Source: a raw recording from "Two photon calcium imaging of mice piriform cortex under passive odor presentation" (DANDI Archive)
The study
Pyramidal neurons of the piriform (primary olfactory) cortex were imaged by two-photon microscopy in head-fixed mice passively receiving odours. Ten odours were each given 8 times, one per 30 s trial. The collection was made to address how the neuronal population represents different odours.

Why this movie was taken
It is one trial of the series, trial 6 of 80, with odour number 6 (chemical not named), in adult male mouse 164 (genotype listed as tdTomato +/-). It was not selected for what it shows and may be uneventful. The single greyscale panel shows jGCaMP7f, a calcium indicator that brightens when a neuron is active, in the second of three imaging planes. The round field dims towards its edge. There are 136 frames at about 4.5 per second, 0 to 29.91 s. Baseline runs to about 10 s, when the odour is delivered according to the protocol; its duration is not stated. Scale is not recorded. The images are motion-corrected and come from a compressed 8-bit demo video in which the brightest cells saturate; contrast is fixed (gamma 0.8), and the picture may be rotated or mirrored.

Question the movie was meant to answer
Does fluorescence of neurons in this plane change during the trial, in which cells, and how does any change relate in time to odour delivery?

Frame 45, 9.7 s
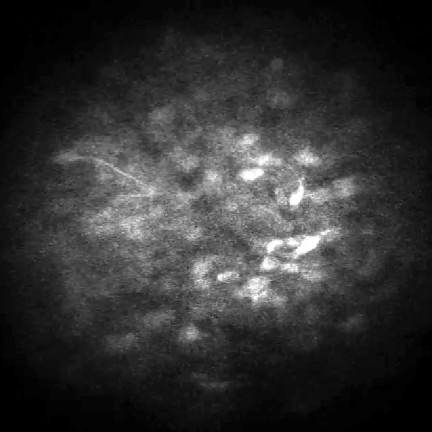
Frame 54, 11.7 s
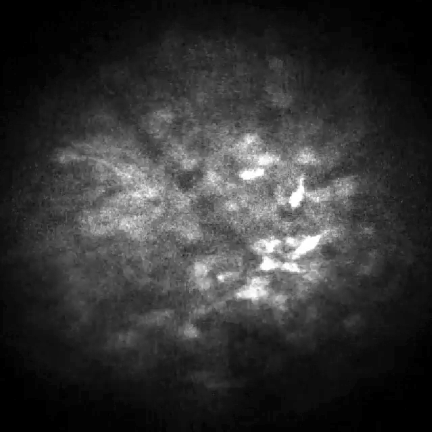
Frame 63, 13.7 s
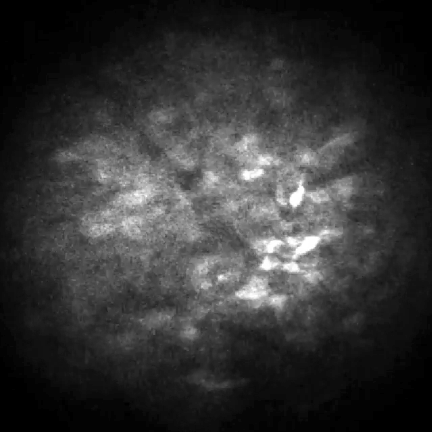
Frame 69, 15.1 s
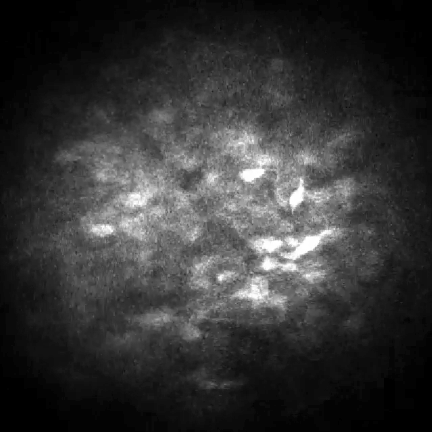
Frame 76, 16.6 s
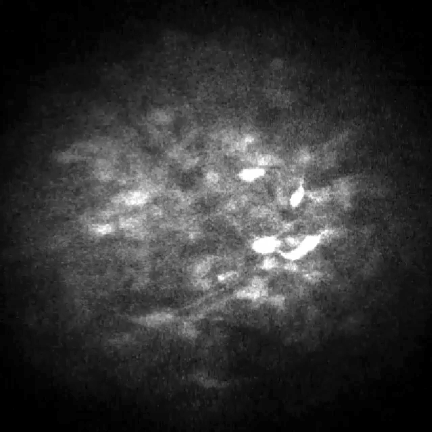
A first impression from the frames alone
Neighbouring structures trade visibility in a slow, partly reversible alternation. Seen: the profile right of the spindle-shaped soma and the trio's uppermost cell are bright early, weak through roughly 10 to 21 s, and return after about 22 s. The spindle's upper process does nearly the opposite: short early, long from about 9 to 21 s, short at about 24 to 27 s, then long again. Inference: such opposite changes could come from competing ensembles under inhibition, but also from a small slow axial drift or tilt that in-plane motion correction cannot remove. The trio's uppermost cell stays bright when the spindle process returns at 28 to 30 s, so a single shared shift does not explain everything. The earlier notes favoured calcium largely from the dark band's contrast, which may be insensitive to small shifts.

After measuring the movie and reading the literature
Apparent see-saw is mostly separate cells flickering
Neighbouring cells in a mouse smell-cortex recording seem to take turns being visible, but in this one trial most bright spots rise faster than they fade, the turns do not line up, and one supposed "return" is a differently shaped structure lighting up.

What is missing comes first: depth was not measured, no other trial can be opened, and my texture test is too weak to rule out a few micrometres of axial movement (2-pixel blur barely changed it; published correlations are 0.81-0.96 over ±5 µm).

The first reader saw a spindle-shaped cell's process seem long when a profile to its right and the top cell of a trio were dim, and vice versa. The brightness changes are real: the process root goes 150, 181, 148, 178 across four epochs, though the length changes by only one to three pixels. Before 22 s all three partners do run opposite to it.

The alternation then breaks down. Only 1 of 3 partners, the lower part of the right-hand profile, stays opposite over the trial (r = -0.81). After 22 s the trio cell and the upper part go with the spindle (+0.87, +0.60), and trio cell and spindle jump together at 27.3 s. The right-hand profile was falling before the spindle rose and did not fall faster then. What "returns" there at 22 s is a narrower lens in the lower part, while the upper part keeps fading. Two overlapping structures is the simplest reading; two cells is inference.

Are these calcium signals? In 51 of 54 active spots rises are sharper than falls (46 of 54 by largest step); simulated drift on one to three axes with random signs gives about half, never above 72%. Change maps show whole cells with processes, not displaced edges.

Several results go the other way. The two parts of the right-hand profile fall faster than they rise, so the asymmetry is absent in a structure at issue. The spots are not independent: a shared slow component exceeds chance, also after detrending (42% v 30%, 32% v 22%), as do strongly opposed pairs (7.8% v 4.5%). Three-axis drift is not excluded by the variance spectrum. Decays of 7-12 s are slow for this indicator. Inactive texture drifts slowly. I therefore lower calcium transients in separate cells to about 75%, drift as main cause 14%, competition 8%. Competition gains nothing from proximity: near pairs are no more opposed than far ones.

The spindle's first rise precedes the nominal odour. Overlap in the optical section, threshold effects and a 30 s excerpt can all help create an impression of alternation. The nearest opened papers already show opposite changes from depth shifts (PMC7318612) and intermixed activated and suppressed piriform cells (PMC5438249). The record reports nothing on these cells. I find this ordinary.

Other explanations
1. Slow axial drift or tilt as the main cause, about 14%. For: documented opposite changes at different depths (PMC7318612); the right-hand profile changes shape and lacks the fast-rise asymmetry; a shared slow component exceeds chance; the variance spectrum of three-axis drift (50, 31, 16%) is nearer the data (42, 19, 10, 8, 5%) than one-axis drift (97%), so the spectrum rejects only a single axis. Against: 51 of 54 positive skew; onsets not shared across decliners; no return of inactive texture to its early state at 24-27 s (0.91). Limits: 2 px blur moved the texture score only 0.951 to 0.948, a blind test, and published cytoplasmic-label correlations are 0.81-0.96 over ±5 µm. Texture similarity did fall steadily, 0.956 to 0.899, as slow drift would also give. A few local block shifts reach 0.3-0.7 px, mainly at dim edges or changing cells.
2. Competing ensembles under inhibition, about 8%. For: lower part r = -0.81 and all partners negative before 22 s; excess of negative pairs over chance. Against: declines begin before the spindle rises; 2 of 3 partners go with the spindle after 22 s; only 1 of 54 spots has r < -0.5 to the spindle root, 10 have r > 0.5; strong anticorrelation is no commoner at 25-60 px (16%) than 200-400 px (18%).
3. Display or saturation alone, about 3%. The unsaturated process rises from 62 to 107 above its flanks at y=180, so not the sole cause. Projection within the optical section could merge two structures into the right-hand profile; the contrast threshold helps make the process look longer. Epoch averaging cannot create the single-frame differences. The 30 s excerpt can produce chance opposite trends.

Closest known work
NEAREST, opened: PMC7318612 (passages). z-motion makes two V1 boutons at different depths change in opposite directions with running. Same: reciprocal change of neighbouring structures. Different: small boutons, running-linked, depth measured with a second channel; here depth is unmeasured.
PMC5438249 (passages opened): piriform GCaMP6s imaging under ketamine/xylazine; odours activate some neurons and suppress others without spatial organisation. Same: intermixed increases and decreases. Different: anaesthetised and odour-evoked; here the spindle rises before the odour.
PMC5871355 and PMC5823956 (abstracts only): overlapping or out-of-focus cells mix signals in one region.
Tantirigama et al. 2017 PNAS, spontaneous activity in piriform cortex: seen only as a citation in PMC5438249, not opened; a lead.
Left as new: nothing beyond one more single-trial example.

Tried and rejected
Shared lateral motion: residual too small. Same-shape return of the right-hand profile. Neighbour-specific anticorrelation: no distance effect. Full independence of cells: rejected, a shared slow component exceeds chance. My first drift simulation (44%) used an over-smoothed waveform and is replaced by a check. Synchronised jumps: the busiest second holds 6 of 54 largest rises, p = 0.27. Texture correlation as a depth gauge: too insensitive. Automatic onset fits were unreliable without an isolated step (dim process, lower part, cluster A); only clear steps are used.

